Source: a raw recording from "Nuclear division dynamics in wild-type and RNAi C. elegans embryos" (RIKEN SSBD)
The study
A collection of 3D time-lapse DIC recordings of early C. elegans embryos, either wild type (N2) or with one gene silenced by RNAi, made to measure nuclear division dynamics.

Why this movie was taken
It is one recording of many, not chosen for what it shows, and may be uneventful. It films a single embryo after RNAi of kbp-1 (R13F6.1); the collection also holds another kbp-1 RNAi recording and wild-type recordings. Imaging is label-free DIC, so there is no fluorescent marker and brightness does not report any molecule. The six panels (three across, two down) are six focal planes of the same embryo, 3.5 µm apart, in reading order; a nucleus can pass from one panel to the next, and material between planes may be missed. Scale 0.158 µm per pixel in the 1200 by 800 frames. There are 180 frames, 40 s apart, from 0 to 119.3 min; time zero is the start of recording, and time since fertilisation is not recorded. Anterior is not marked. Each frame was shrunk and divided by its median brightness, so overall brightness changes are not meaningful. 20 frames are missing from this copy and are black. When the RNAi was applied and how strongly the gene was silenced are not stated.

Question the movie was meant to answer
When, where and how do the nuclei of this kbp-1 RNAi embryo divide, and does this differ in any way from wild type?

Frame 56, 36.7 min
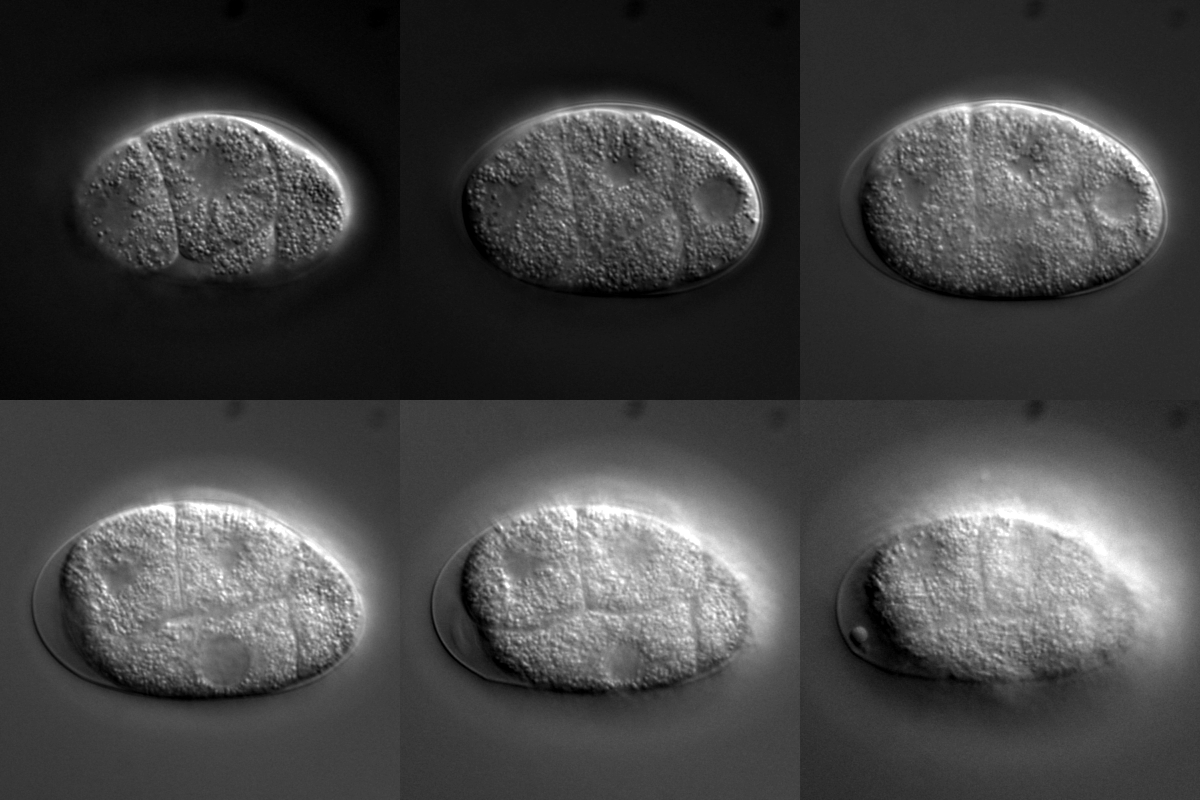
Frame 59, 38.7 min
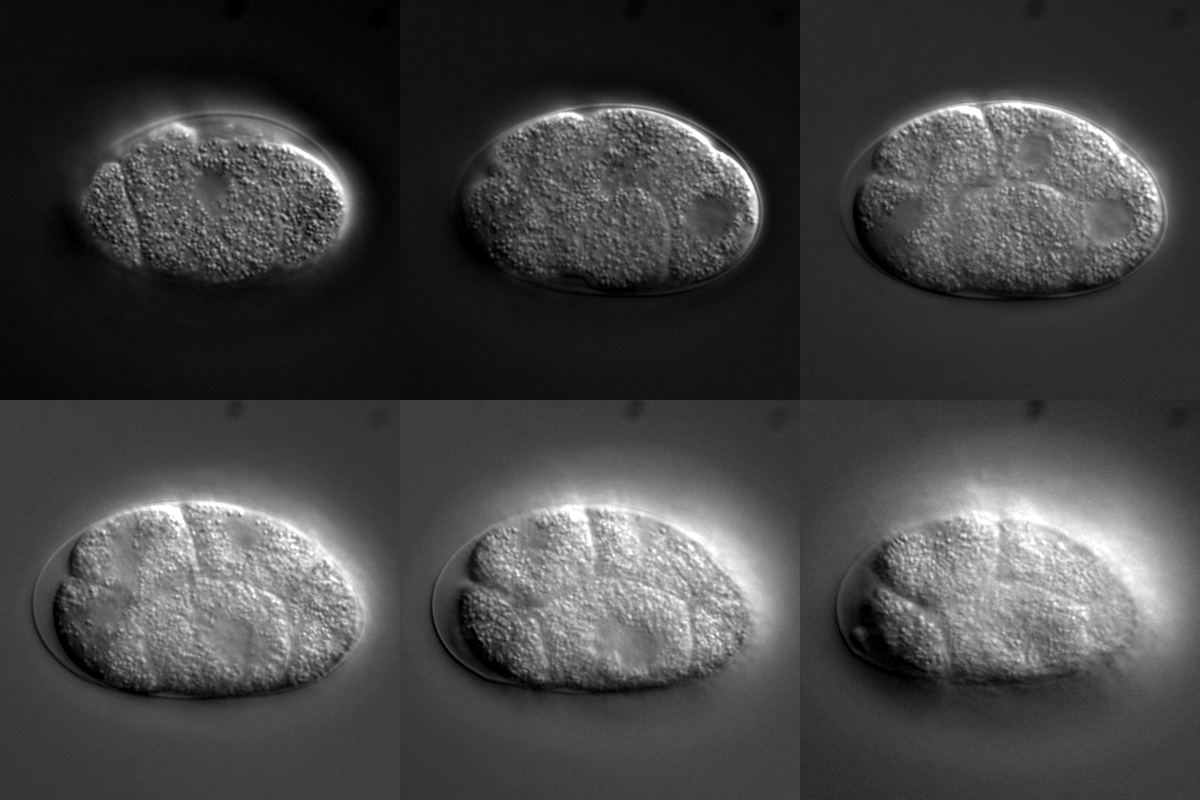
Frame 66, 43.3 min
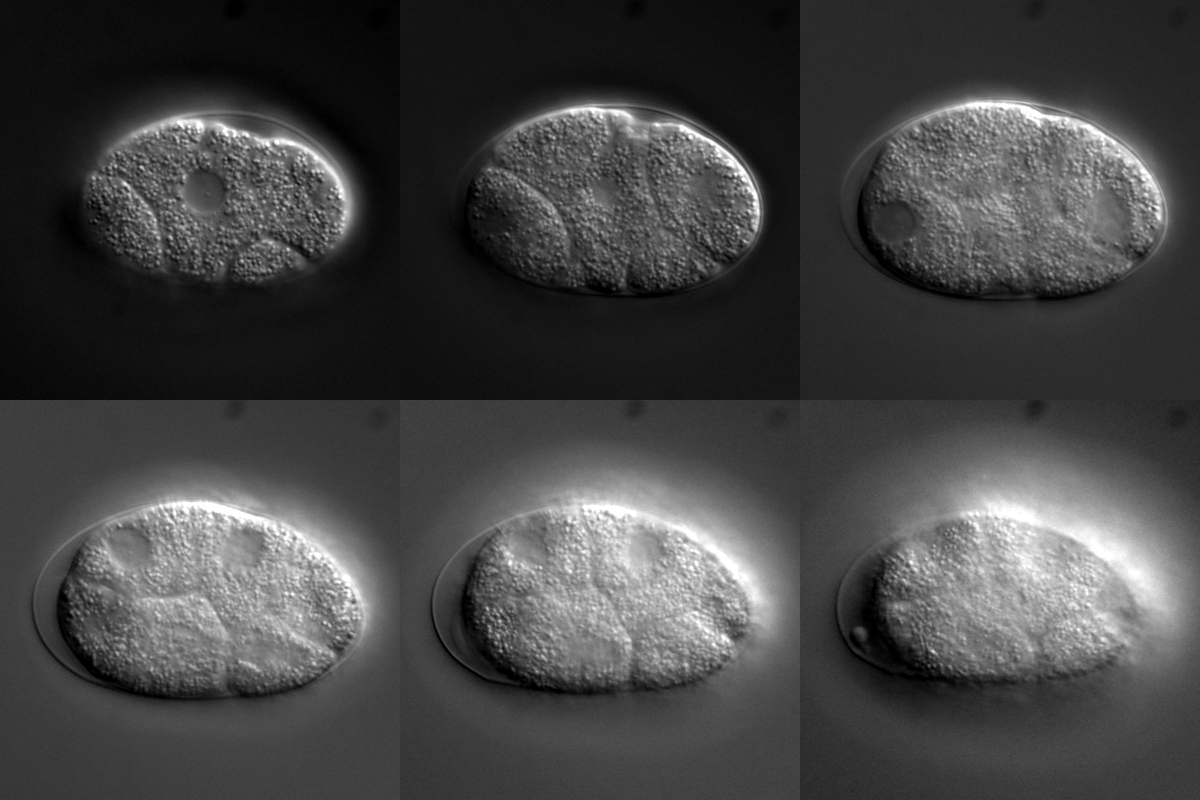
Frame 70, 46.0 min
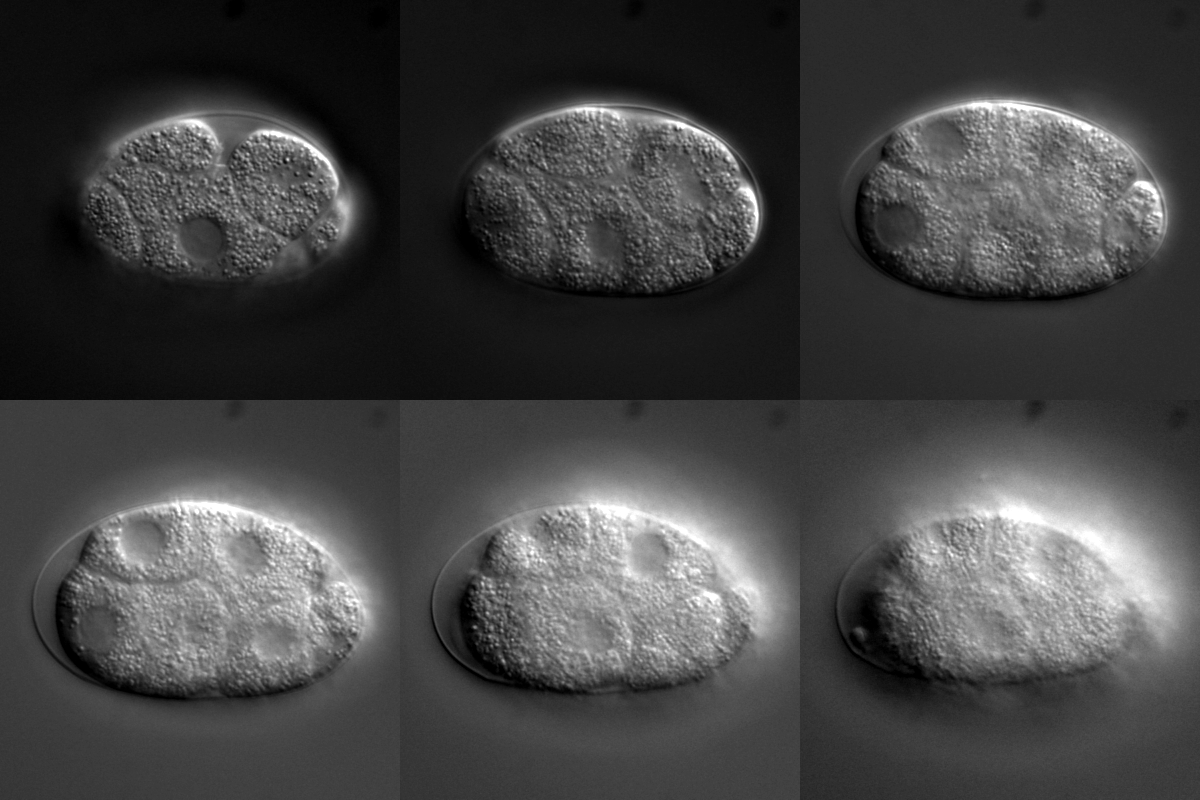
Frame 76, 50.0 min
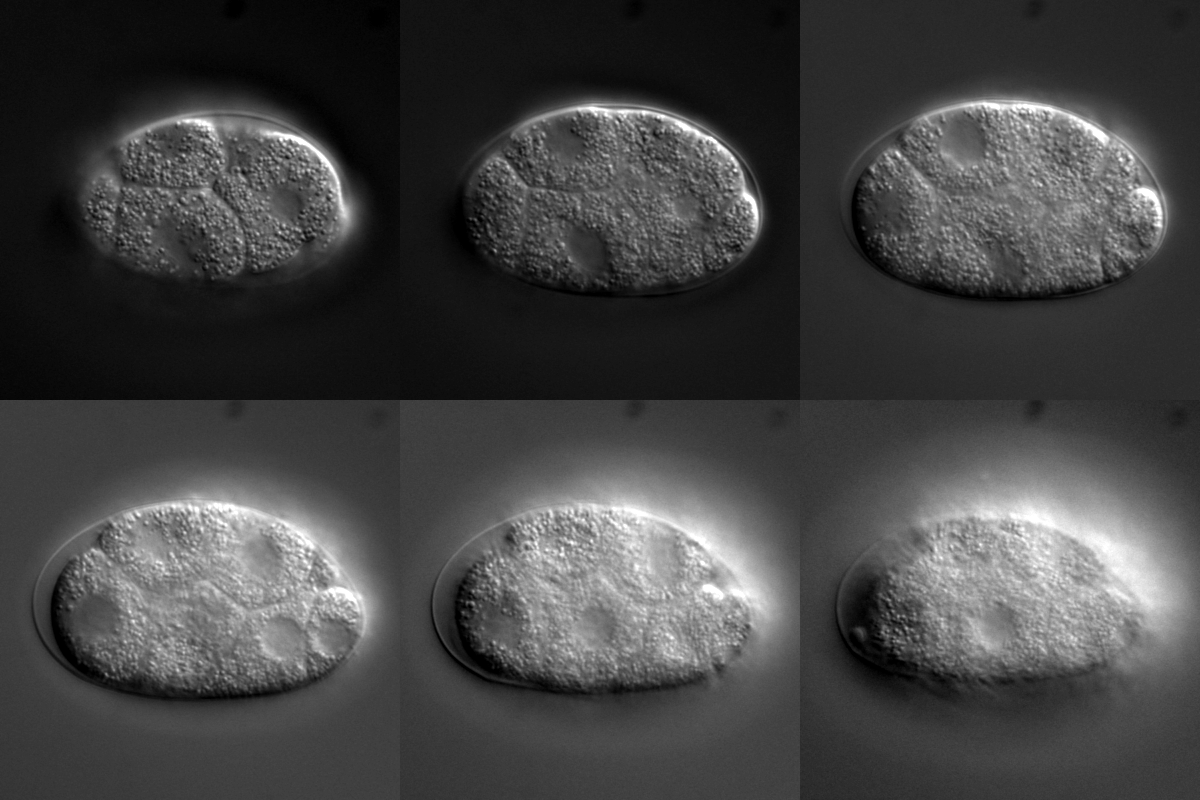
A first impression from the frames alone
Rolling inside the eggshell may reverse: one direction at about 36–46 min, partly the other at about 50–57 min. Around 36 min EMS sinks and P2 becomes slightly shallower. At 44–46 min ABpl moves ventrally on the shallow face, and ventral E sinks. Both suggest the left face turning ventrally. Between 50 and 57 min P3's nucleus instead rises from planes 4–5 to planes 2–3, E becomes shallower and C moves dorsally, as a reverse turn would produce. MS staying deep and C becoming shallower do not fit a rigid turn, so a partial reversal mixed with local pushing is the inference. Each episode falls near an AB or P2 division, so mitotic rounding or chiral cortical flow could turn the cell mass. The notes treated the later shift as local displacement only.

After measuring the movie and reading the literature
Early worm embryo rocks inside its shell
Inside its stationary eggshell, this early worm embryo rolled about its long axis by tens of degrees, forwards and backwards around its cell divisions; a large forward roll followed by a smaller backward one was also clear in three of four wild-type embryos.

Does this kbp-1 RNAi embryo turn inside its shell and then turn back? Yes, though not quite as described. Two tests that the mechanism needs could not be run: embryos lying other side up, and a known synthetic roll to calibrate the angle.

If the cell mass rolls about its long axis, shallow planes move one way across the image and deep planes the other. From 35 to 61 min they do: at f63 the plane medians run from -6 px at the shallow face to +4.4 px at the deep face, and at f58 the opposite way. Shell edge and polar body stay put. Each panel is a single plane, with no projection, so projection cannot create this. Blur between planes would weaken a depth gradient, not make one. Taking medians over windows can hide cells moving against the rest, and displacements over 14 px are lost.

Four turns follow one another: left face ventral by about 26 degrees as ABa and ABp divide, back by 14 near EMS division, ventral by 28 as P2 divides and ABpl moves, then slowly back by 15 around the division of the four AB cells. The first reader merged the first three. Sizes vary several-fold with settings, and at the strictest cut-off the signal vanishes. Shear along the long axis, which a pure roll would not give, reached half the roll.

Seven nuclei support the third turn (+21 degrees; texture +18). For the last turn, the fit to C, MS, E and P3 explains 29% of the motion beyond translation and its sign depends on C; P3 climbs 8 um, too far for roll alone. 'Partial reversal mixed with local pushing' is fair.

In all, 5 of 6 embryos show the main forward turn and the later reverse, including 3 of 4 wild type; other3 shows neither clearly. The earlier reverse is clear in 3 of 6, the full sequence in 2 of 6. Each trace resembles the mean of the others (p 0.007-0.042), though these tests share data. kbp-1 loss is not needed.

The main turn fits the known global rotation of the 8-cell embryo (PMC8794267) and the timing of ABpl's movement (PMC6776615). What remains new is the trace in live embryos and the partial return. I found no report of it, but Pohl and Bao 2010 and Schonegg 2014 were not opened.

The cause is untested. Cytokinetic rings, chiral flow, migration and relaxation all remain possible, and because all six embryos appear to lie the same side up, the shared direction may reflect chirality or mounting.

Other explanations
1. Drift, focus change or spliced frames. Against: opposite motion in different planes, stationary shell and polar body, black frames skipped. 0.02.
2. Purely local displacement, no roll. For: window-level variance explained at most 0.44; axial shear of up to 15 deg in the main movie; P3 rise exceeds the rest; ABpl moves far more than the roll predicts; 50-57 min nuclear fit depends on C. Against: both halves agree; six-plane fits are good in the fast frames; two methods agree at 44-49 min. As the whole story: 0.1 for 36-51 min, 0.3 for 51-61 min.
3. kbp-1-specific defect. Against: forward turn and later reverse in 3 of 4 wild-type movies. For: the four-turn sequence is clear or weak in 2 of 2 kbp-1 embryos but in only 1 of 4 wild type, too few to test. 0.05.
4. Turn about a tilted axis, or depth-dependent axial flow. For: axial shear accompanies the roll, and in other3 (-19) exceeds it (+8). Likely contributes; 0.5.
5. Counter-rotating halves without net roll. Against: halves share sign in 4 of 4 main-movie phases. For: in other2, other5 and other6 the halves differ in the early reverse phase. 0.1.
6. Relaxation of a flattened embryo. For: compressed 6- to 8-cell embryos tend to flatten into the AP-DV plane (PMC8794267). Compression of these embryos was not measured. Contributing: 0.4.
7. Ring-driven torque against the shell, as at AB division (PMC11194556). Timing fits; untested. Contributing: 0.4.

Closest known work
Nearest: PMC8794267 (passages read): says the 8-cell stage allows long-range ABpl migration 'as well as the global rotation of embryo', in embryos compressed along L-R. Same: stage and whole-embryo turn. Left as new: an angle-time trace in live embryos, and the reversals, which the passages read do not give.
PMC6776615 (passages read): chiral morphogenesis 'with invariant directionality'; ABpl ventral movement 300-400 s after ABp cytokinesis, then P2 division. Same: timing and direction of the main turn. Differs: one cell's cortex, no embryo roll measured in the passages read.
PMC11194556 (passages read): the two-cell embryo is free to rotate in its shell and the AB ring turns it whole. Same: kind of motion, possible cause. Differs: earlier division.
PMC4269833 (passages read) and PMC7394549 (passages read): chiral flows and about 20 deg skew of ABa/ABp; both cite rotation of the zygote at first division (Schonegg 2014, not opened). Differs: skew of cells, no reversals.
PMC6803361 (abstract only): compression induces rotational cortical flow during cytokinesis.

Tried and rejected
A background PIV job died and was replaced by a faster in-call version. A first per-frame table dropped frames with few windows, such as f80; interval sums use the looser set. Nuclear tracks of dividing AB cells after f79 and of P3 before f72 (mistracked) were not used. Cut-off 0.6 abolished the signal; traced to few, slow windows. Settings were varied only in the main movie. A four-turn sequence common to all embryos was considered and dropped: clear in 2 of 6. No synthetic-roll test was run, so angles are uncalibrated apart from the nuclear fit.

